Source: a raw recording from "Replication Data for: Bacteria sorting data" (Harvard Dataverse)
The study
Group A Streptococcus is passed through a deterministic lateral displacement (DLD) device, a microfluidic pillar array that sorts particles by effective size around a critical diameter (Dc). The deposit holds all videos and images of bacteria in the device (device 1 in the paper) and in batch.

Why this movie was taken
It is one of several short clips of passages along pillar rows; others show outlets and a reservoir. It is labelled first Dc, probably the section with the first critical diameter, and cropped by the authors to about two pillar rows. Large fixed circles are pillars; small moving objects are inferred to be bacteria or clusters. Flow runs left to right. The species is non-motile, so movement is passive; whether the cells were alive is not recorded. Top: transmitted light, probably brightfield, no fluorescent marker. Bottom: same frames, smoothed, static background and pillar vibration subtracted; mid-grey means no change, dark and bright are optical contrast, faint pillar outlines are artefacts. All 62 frames are shown, enlarged 2x, from a JPEG-compressed source. Magnification is 40X by file name; frame interval, scale, strain and flow rate are unknown. No stimulus is recorded.

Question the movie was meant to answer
What path do bacteria take relative to the pillar rows, and how are they oriented and shaped as they pass?

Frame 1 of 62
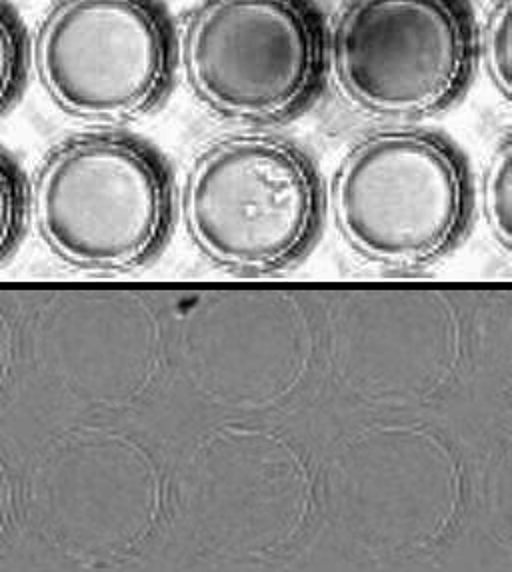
Group A Streptococcus (*Streptococcus pyogenes*) is a non-motile coccus, known from other work to be just under a micrometre across. Streptococci divide in successive parallel planes, and daughters whose shared wall is not cleaved stay joined as pairs and chains [PMC5393624], so one strain presents many lengths at nearly constant width. Here the pillar array reads out that shape. In slow laminar flow, a particle whose effective radius keeps its centre outside the stream layer nearest a pillar is bumped along the row. A smaller one follows its layer and zigzags, but it too passes several pillars between lane changes. A rigid sphere has one effective size, but a chain's depends on whether it lies along the flow, tumbles, bends or is pressed against a pillar. The clip therefore tests which path a bacterial particle takes and in what posture.

At this moment one particle, probably a short chain or small cluster, sits in the gap between two neighbouring upper-row pillars, close to the upstream shoulder of the second. It is elongated, about a fifth of a pillar diameter long, and tilted to the flow axis. Individual cocci are not resolved, so cell number is unknown. The lane between the two rows holds no clear bacterium. A single frame cannot yet distinguish bumping from zigzagging.

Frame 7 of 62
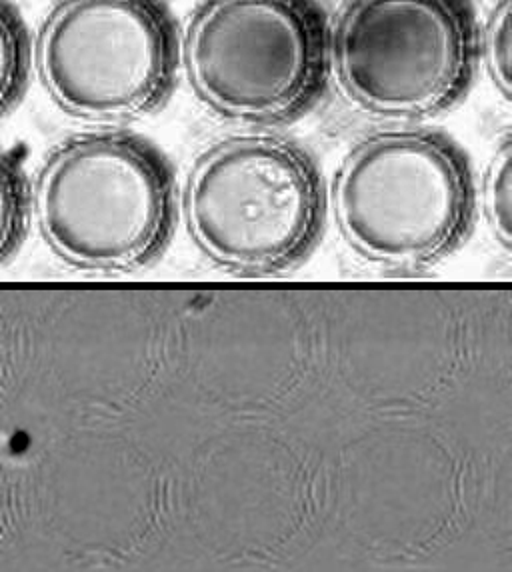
Flow delivers a second bacterial particle, a compact cluster or chain, into the lane between the rows. It enters around frame 3 and by frame 7 has just passed the shoulder of the lower-row pillar at the edge of the view, its centre sinking slightly toward the gap downstream. That dip suggests the streamlines bend into the gap behind the pillar; the next pillar will show whether the particle is lifted back into the lane or follows them through. Its outline is nearly round, which could mean a tight clump or a chain tilted out of the focal plane.

The first particle creeps along the upper pillar's upstream shoulder at about a third of the newcomer's distance per frame, losing over a third of its contrast. It does not tumble, but its outline becomes less tilted and breaks into streaks as it meets the pillar rim, so a small turn cannot be told from distortion. In laminar flow, speed falls to zero at walls, so it probably rides close to the pillar, floor or ceiling; brief adhesion is possible. Fading could reflect a change in height or overlap with the rim.

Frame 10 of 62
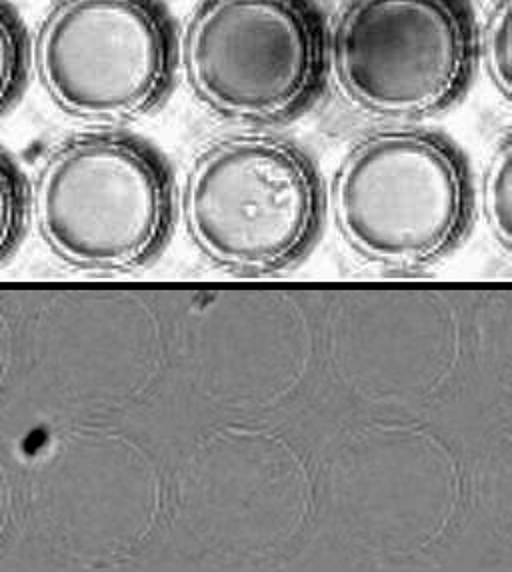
The bacterial particle in the lane has stopped sinking and now crosses the mouth of the gap behind the edge pillar, its centre staying almost level as it nears the next lower-row pillar. That favours bumping, though it must still clear this pillar's upstream shoulder. It now shows an elongated outline, its leading end tilted up into the lane, and by frame 10 two lobes are faintly visible. This suggests a short chain or two joined clumps rather than the compact, round cluster I described; at frame 7 the pillar rim probably masked part of its length.

The clearer tilt could also include some real rotation, since shear turns elongated particles. The posture matters because tilting across the flow holds the chain's centre farther from a wall than lying parallel to it, raising its effective size.

The first particle still creeps along the upper pillar, at about a third of this speed or less, its tilt little changed, consistent with drag near a wall.

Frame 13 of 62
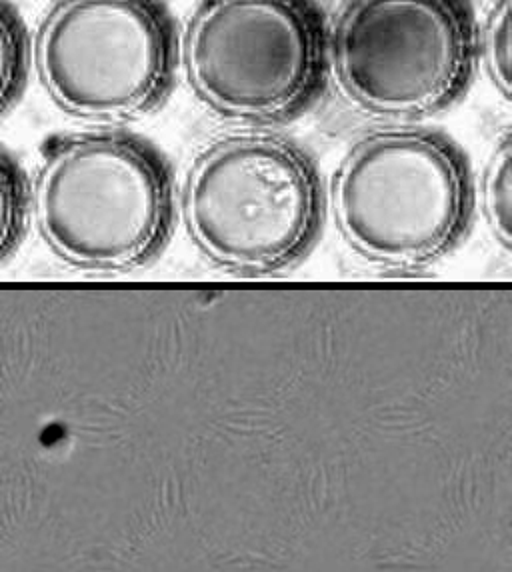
The bacterial particle in the lane is now being lifted past the next pillar. Instead of entering the gap, it reaches the lower-row pillar and rises along the upstream shoulder, its centre lifting slightly as it advances at a fairly steady pace. It therefore lies outside the stream layer that turns down through this gap. That is what bumping would look like, although one gap does not show whether its effective radius exceeds the critical value or whether it will do the same at every pillar.

It also turns, its raised leading end tipping toward the flow direction, so that by frame 13 it lies roughly along the pillar's wall. Fluid moves faster farther from the wall, so shear would turn a passive chain this way. Its length hardly changes as it turns, so nothing here shows bending, though overlap with the pillar rim limits what can be read.

The first particle creeps still more slowly along its pillar and is now leaving the cropped view, so part of its apparent shrinkage is simply truncation.

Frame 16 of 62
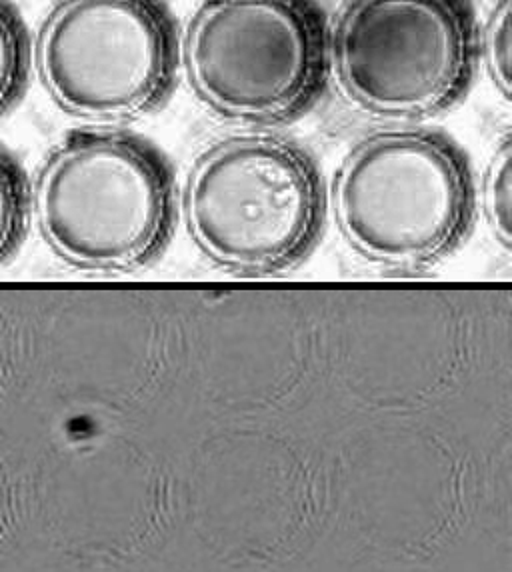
The bacterial particle completes its climb over the upstream shoulder of the pillar and accelerates into the narrow lane between the two rows. Its forward step grows from about 6 before frame 13 to 10 by frame 16 (in image units), as expected where the pillars squeeze the flow. Its centre rises by the same amount in each frame, so its path flattens as the wall levels out.

It also keeps turning, from a clear tilt at frame 13 to lying almost along the flow by frame 16, so its long axis stays roughly tangent to the curving wall. Wall shear, perhaps helped by contact, would do this to a passive chain. In this posture its width, rather than its length, probably sets how near its centre can come to the pillar, so its effective size may be smaller here than when it was tilted. Its outline overlaps the pillar's rim, so its shape and its distance from the wall remain uncertain.

The first particle still creeps, at about a quarter of this speed, now mostly cropped away.

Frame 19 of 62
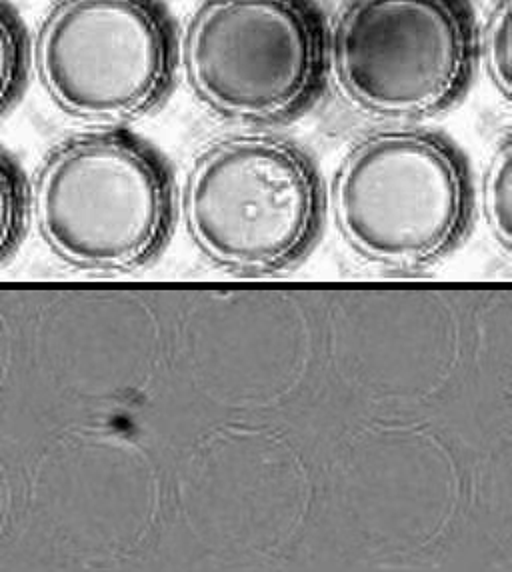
The bacterial particle crosses the crest of the pillar through the narrowest part of the lane, where it moves fastest, and by frame 19 reaches its downstream shoulder. Its step lengthens by another third as it enters the narrowest part, then holds nearly constant at well over twice its speed in the open gap, as expected for a passive body in squeezed fluid. Its centre lifts slightly, then levels, so it has not yet dipped toward the gap behind the pillar.

The particle goes on turning with the wall: it lies almost along the flow near the crest, and its leading end now tips slightly downward. Its rotation has thus carried it through the flow direction, probably driven by curved streamlines and wall shear. If it is a short chain, this low-profile posture brings its centre closest to the wall just before the next gap, where it may enter or be carried across.

The fainter spot keeping pace at the upper pillar's rim is probably refracted light, though a second cell cannot be excluded. The first particle is too cropped to judge.

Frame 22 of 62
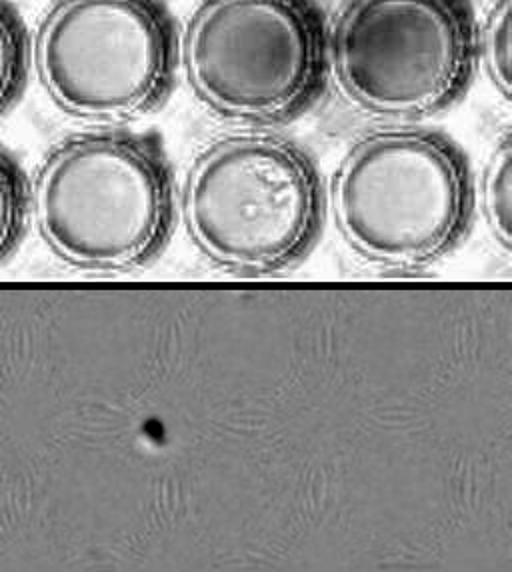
The bacterial particle leaves the narrow lane and begins to follow the flow into the wider space behind the pillar. Its centre, level at the crest, now sinks slightly with each frame, and its forward steps shorten to roughly half by frame 22. Fluid slows as the channel cross-section widens, so a passive particle should slow too; drag from the nearby wall may add to this, but nothing here requires adhesion.

The particle also keeps turning with the pillar's curve: its leading end tips further down, and by frame 22 its long axis slopes clearly toward the gap. This repeats the dip seen at frame 7, so sinking alone does not signal a zigzag. Bumping would require it to level off again across the gap.

The fainter spot by the upper pillar fades and vanishes while the particle stays distinct, strengthening the case for refracted light rather than a second cell.

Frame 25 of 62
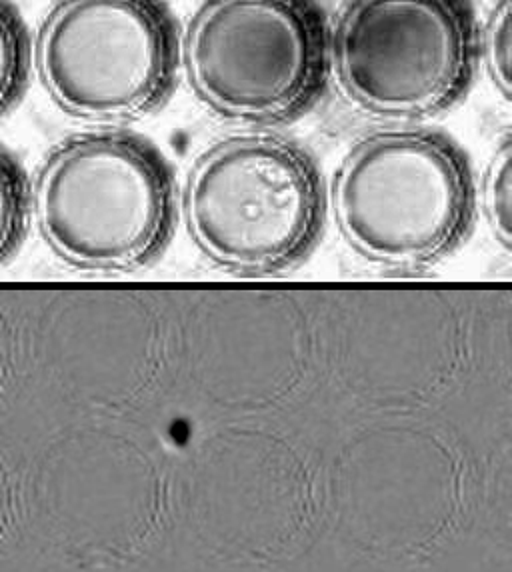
The bacterial particle is now crossing the mouth of the second gap instead of dropping into it, so it is probably being bumped again. Its sinking weakens through frame 24 and its centre is level or very slightly higher by frame 25, midway between the two lower-row pillars. It crosses this gap about a third of its own length higher than it crossed the first, so the pillar it has just passed moved it sideways, away from the row. Its steps stop shortening and recover slightly, consistent with moving away from the slow fluid at the wall. The next pillar's upstream shoulder remains to be cleared.

The particle also keeps rotating in the same sense. Its leading end points down toward the gap through frame 24, and by frame 25 its long axis stands nearly across the flow. This suggests end-over-end tumbling, as shear beside a pillar would drive in a passive chain. Standing across the flow probably enlarges its effective size just where streams divide. Clear of the pillar rim, it again looks short and uneven, with a narrower lower end, fitting a few joined cocci, though individual cells remain unresolved.

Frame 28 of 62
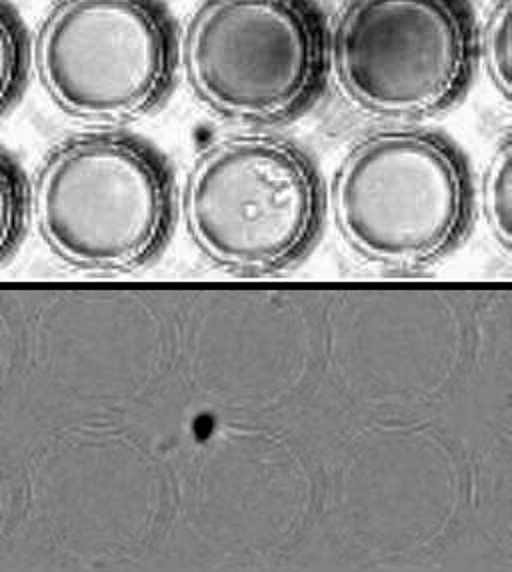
The bacterial particle is now lifted a second time: it climbs the upstream shoulder of the next lower-row pillar. Its centre rises with each frame, and its steps, shortest in the middle of the gap, lengthen again by about a sixth by frame 28, the start of the speed-up expected where pillars converge. Two pillars in succession fit bumping, but a particle below the cutoff can also pass a few pillars before it changes lane.

The particle stands nearly across the flow, narrow end toward the pillar, and by frame 28 its upper end leans slightly downstream. That continues the same sense of rotation, so it has tumbled nearly half a turn since frame 10, approaching the raised-front posture with its ends exchanged. Its shorter outline at frame 28 may be overlap with the pillar rim.

A faint, slower mark appears behind it from about frame 26, near the previous pillar. It could be a separate small particle or a subtraction artefact.

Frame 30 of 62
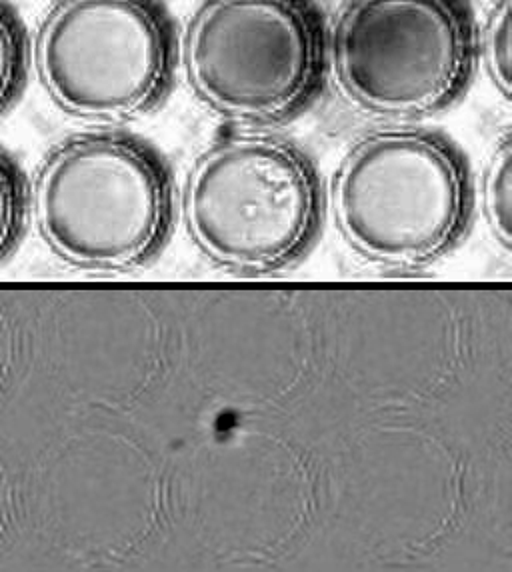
The bacterial particle is still being bumped and now enters the narrow lane above the second pillar. Its centre keeps rising and its steps lengthen again, as expected for a passive body in fluid squeezed between two pillars. Its upper, denser end leans further downstream while a fainter tail trails toward the pillar wall, so the tumble continues. Fluid farther from the wall is faster and would push that end ahead. The tail could be a narrower end of a chain, but overlap with the pillar rim prevents a count.

The faint mark behind it moves steadily downstream at roughly half this speed, so a separate small particle now looks more likely than a subtraction artefact. It might be one or two cocci, or debris. It sits lower in the gap mouth, nearly level, where a smaller effective size could favour zigzagging.

Another faint mark moves along the cropped top of the upper pillar, past its crest; it may be the first particle re-emerging.

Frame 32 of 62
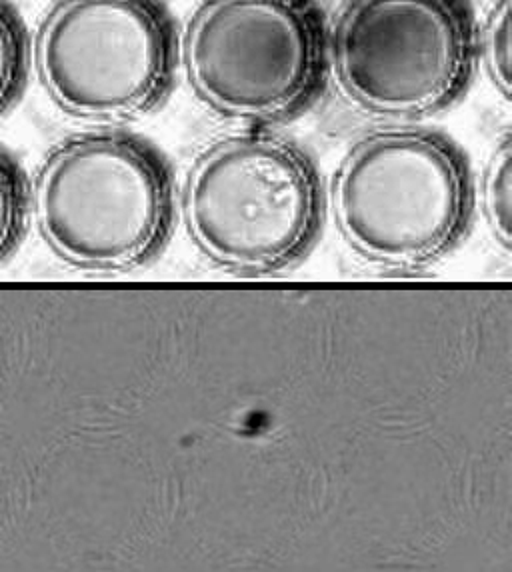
The bacterial particle completes its second climb in the narrow lane: it stops rising, reaches the crest still accelerating, and is just past it by frame 32. It is passively carried over the pillar in the fastest fluid, at about twice its speed in the middle of the gap, so the next test is whether it levels off again across the gap behind.

Its denser leading end still sits above a trailing end nearer the wall, and the trailing part swings further behind, so rotation toward the flow continues. At the previous crest it lay almost along the flow; here it looks more steeply tilted, suggesting that the tumble is not locked to the pillar spacing. The pillar rim may distort the thin trailing part, so this comparison is tentative.

The small particle behind moves at about a third of this speed, but mostly because it is still in the slow gap: there the larger one was itself slower, and the small one makes about 60% of its pace. It rises slightly toward the same pillar's shoulder. That weakens my suggestion that it would zigzag: small or not, it has not turned down into the gap so far.

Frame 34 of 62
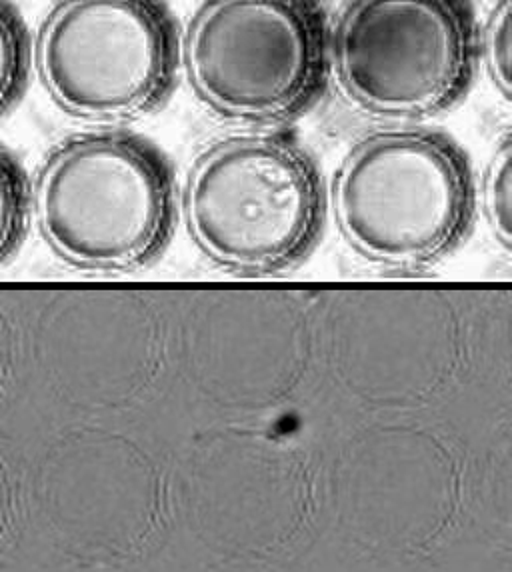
The bacterial particle leaves the narrow lane and starts down the downstream shoulder of the second pillar. Its centre sinks only slightly, and its second step is a little shorter than its first, the start of the slowing expected as fluid spreads into the wider space. The same shallow dip preceded both earlier gaps, so it does not yet mean zigzagging.

The particle also keeps turning toward the flow, but its leading end is still raised at frame 34. At this point on the previous pillar that end already tipped downward, which strengthens the case that tumbling is out of step with pillar spacing. It may therefore meet this gap in a different posture, and so with a different effective size.

One correction: the thin trailing part was probably partly a rim artefact, because a fine line now lingers along the pillar edge while the compact body moves on.

The small particle still creeps and rises slightly at the upstream shoulder, at about a third of this speed, fading near the rim.

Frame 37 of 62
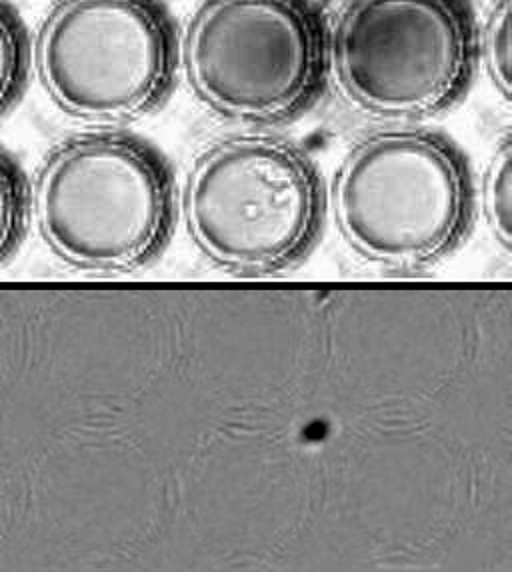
The bacterial particle moves into the wider space behind the second pillar and is starting to level off at the mouth of its third gap. Its centre first sinks faster, then less in each frame, just short of midway to the next pillar. That resembles the approach to its last climb, so a third now looks more likely than a zigzag. Its forward steps shorten by nearly half, as expected where the fluid spreads out and slows.

The particle keeps its leading end raised and turns only slightly toward the flow, whereas at this stage of the previous gap that end pointed down. Levelling off in both postures suggests that its path here does not depend on one particular orientation. Clear of the rim, it looks like a compact oval, fitting a short chain or clump.

The small particle rises along the second pillar's shoulder and appears to speed up toward the narrow lane, then is lost among rim artefacts. The particle at the cropped top edge crosses the upper gap at about a third of the larger one's speed. A faint trail along the pillar top links it to the first particle, so that one too was probably carried past its pillar rather than turning through the gap.

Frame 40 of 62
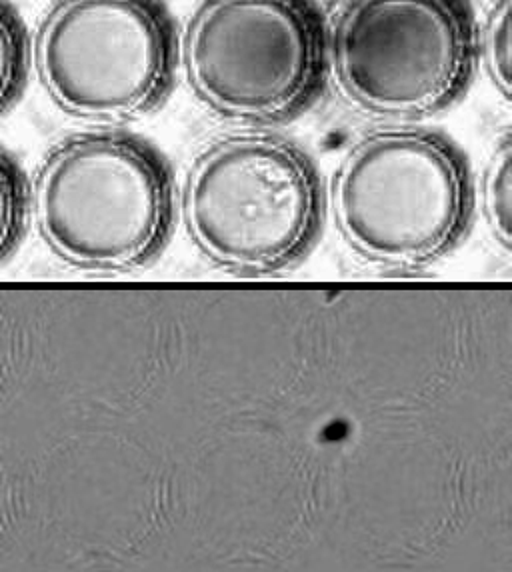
The bacterial particle crosses the mouth of its third gap without being drawn down, so a third climb is now likely. Its centre stays nearly level from frame 37 to 40, and it advances in short, nearly equal steps to just past midway between the second and third pillars. The slowing behind the pillar has therefore ended. It must still clear the next upstream shoulder.

The particle keeps its leading end raised at the same shallow tilt throughout, so its rotation has paused. At the matching point of the previous gap it stood nearly across the flow. A similar level crossing in both postures suggests that staying in the lane does not need one particular tilt. The pause fits weaker shear away from the pillar walls, and an elongated body in shear also turns most slowly when near the flow direction [PMC8000912].

The particle at the cropped top edge advances at about half this speed. A faint smear near the second pillar's crest may be the small particle, but rim artefacts prevent tracking.

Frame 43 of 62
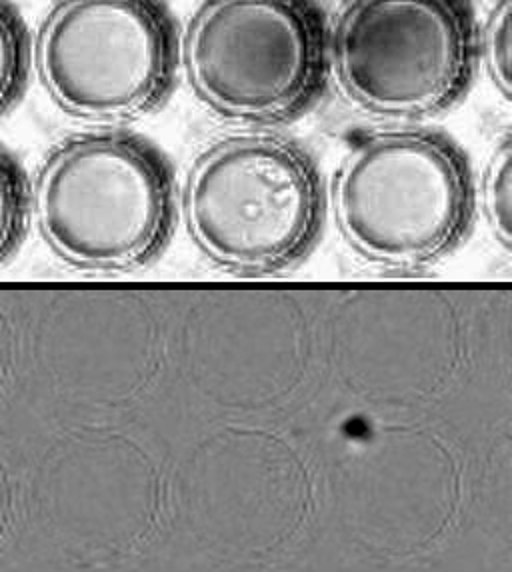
The bacterial particle is beginning its third bump. It reaches the third lower-row pillar's upstream shoulder, and its centre lifts slightly in each frame instead of turning down. Its steps are nearly equal and only marginally longer than before, so the speed-up expected in the narrowing lane has barely begun.

Its clearly raised leading end gives way by frame 42 to a compact, blunt outline with no obvious long axis. A short chain could be turning toward the flow or tipping out of the focal plane. The bright fringe appearing beneath it near the rim may be refraction, so bending or a lost cell cannot be inferred.

A faint mark emerges past the second pillar's crest, probably the small particle last seen on its upstream shoulder. It sinks slightly and covers at least as much distance per frame as the larger particle. If it is the same one, it was carried over this pillar too, further weakening my zigzag suggestion; the next gap will test it. The other particle leaves the cropped top.

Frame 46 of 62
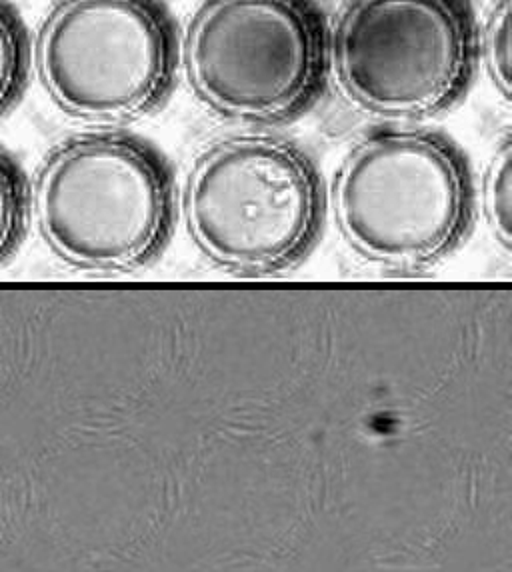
The larger bacterial particle is being lifted a third time. It rises a little in every frame along the third lower-row pillar's upstream shoulder, and by frame 46 it enters the narrow lane just short of the crest. Its steps now lengthen by about a quarter, the speed-up that had barely begun at frame 43, as squeezed fluid carries a passive body faster. Three pillars in a row fit bumping along the row, but may still be too few to catch a lane change.

The particle stays blunt, and dark streaks along the flow cross it by frame 46. A short chain lying parallel to the wall could look like this, but the streaks follow the pillar rim, so the posture is tentative. The faint companion at the upper pillar's rim returns, again keeping pace, which supports refracted light over a second cell.

The small particle advances at about four-fifths of this speed and still sinks slightly at the gap mouth. All earlier dips by the larger particle levelled off, so zigzagging remains open.

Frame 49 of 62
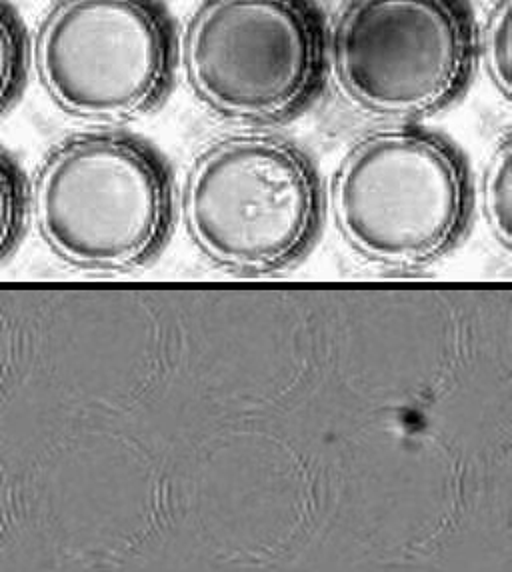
The larger bacterial particle passes the crest of its third pillar near frame 48 and reaches the start of the downstream shoulder by frame 49, in nearly equal steps. Its centre is still rising very slightly at frame 49, so it has not begun to dip. It crosses at about two-thirds of its speed over the second pillar, perhaps because it rides closer to a wall here.

The particle lies nearer the flow direction before the crest, then tips its leading end increasingly down. That resembles the first pillar rather than the second, supporting tumbling out of step with pillar spacing. The companion at the upper pillar breaks up and shifts ahead along the rim, behaving like refracted light rather than a cell.

The small particle stops sinking and crosses midway through the gap almost level, at about 40% of the larger one's present speed but 60% of its speed at that same place. It has therefore not zigzagged here either. This matters for reading the larger one: small particles below a DLD array's cutoff also cross several gaps between lane changes, so three crossings cannot by themselves prove that it exceeds the cutoff.

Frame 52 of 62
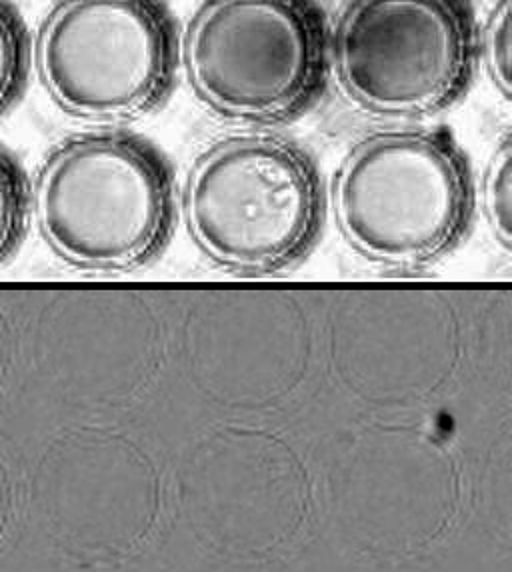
The larger bacterial particle leaves the narrow lane over its third pillar and enters the widening space behind it. Its centre stays nearly level at first, then sinks slightly by frame 52, while its steps shorten by roughly a sixth. The same shallow dip and slowing preceded every earlier gap, as expected for a passive body in spreading flow, so it does not yet signal a lane change.

The particle turns quickly, from a clear downward slope of its leading end at frame 49 to standing nearly across the flow by frame 51, with a dense upper body and a fainter tail near the wall. A continued tumble in the same sense would do this. Wall shear could turn a short chain this quickly, but the tail may be partly rim refraction, as at the second pillar. The companion at the upper pillar again fades and vanishes, as refracted light would.

The small particle creeps almost level to the third pillar's upstream shoulder, at about half this speed, and fades there. It still shows no zigzag.

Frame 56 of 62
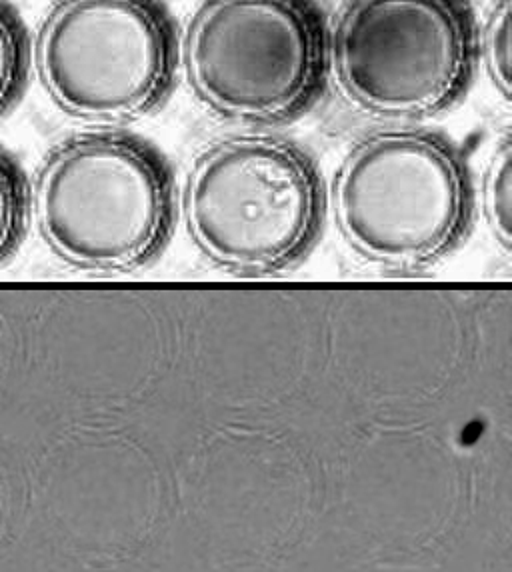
The larger bacterial particle reaches its fourth gap and again levels off, so another climb is likely. Its centre sinks faster at first, then much less, and is almost level by frame 56, about midway between the third pillar and the next. Its forward steps shorten by more than a third over these frames, as expected for a passive body in the slow, spread-out flow behind a pillar. It has yet to clear the next shoulder.

The particle keeps turning in the same sense: from nearly upright, its upper end tips downstream until it forms a raised-front oval, more steeply tilted than in the third gap. The faint tail disappears as the particle leaves the rim, so it was probably refraction. The smooth oval fits a short chain or clump, with no sign of bending or breakage.

The small particle had not faded for good: it reappears and rises slightly along the third pillar's upstream shoulder, at a little over half this speed, again without zigzagging.

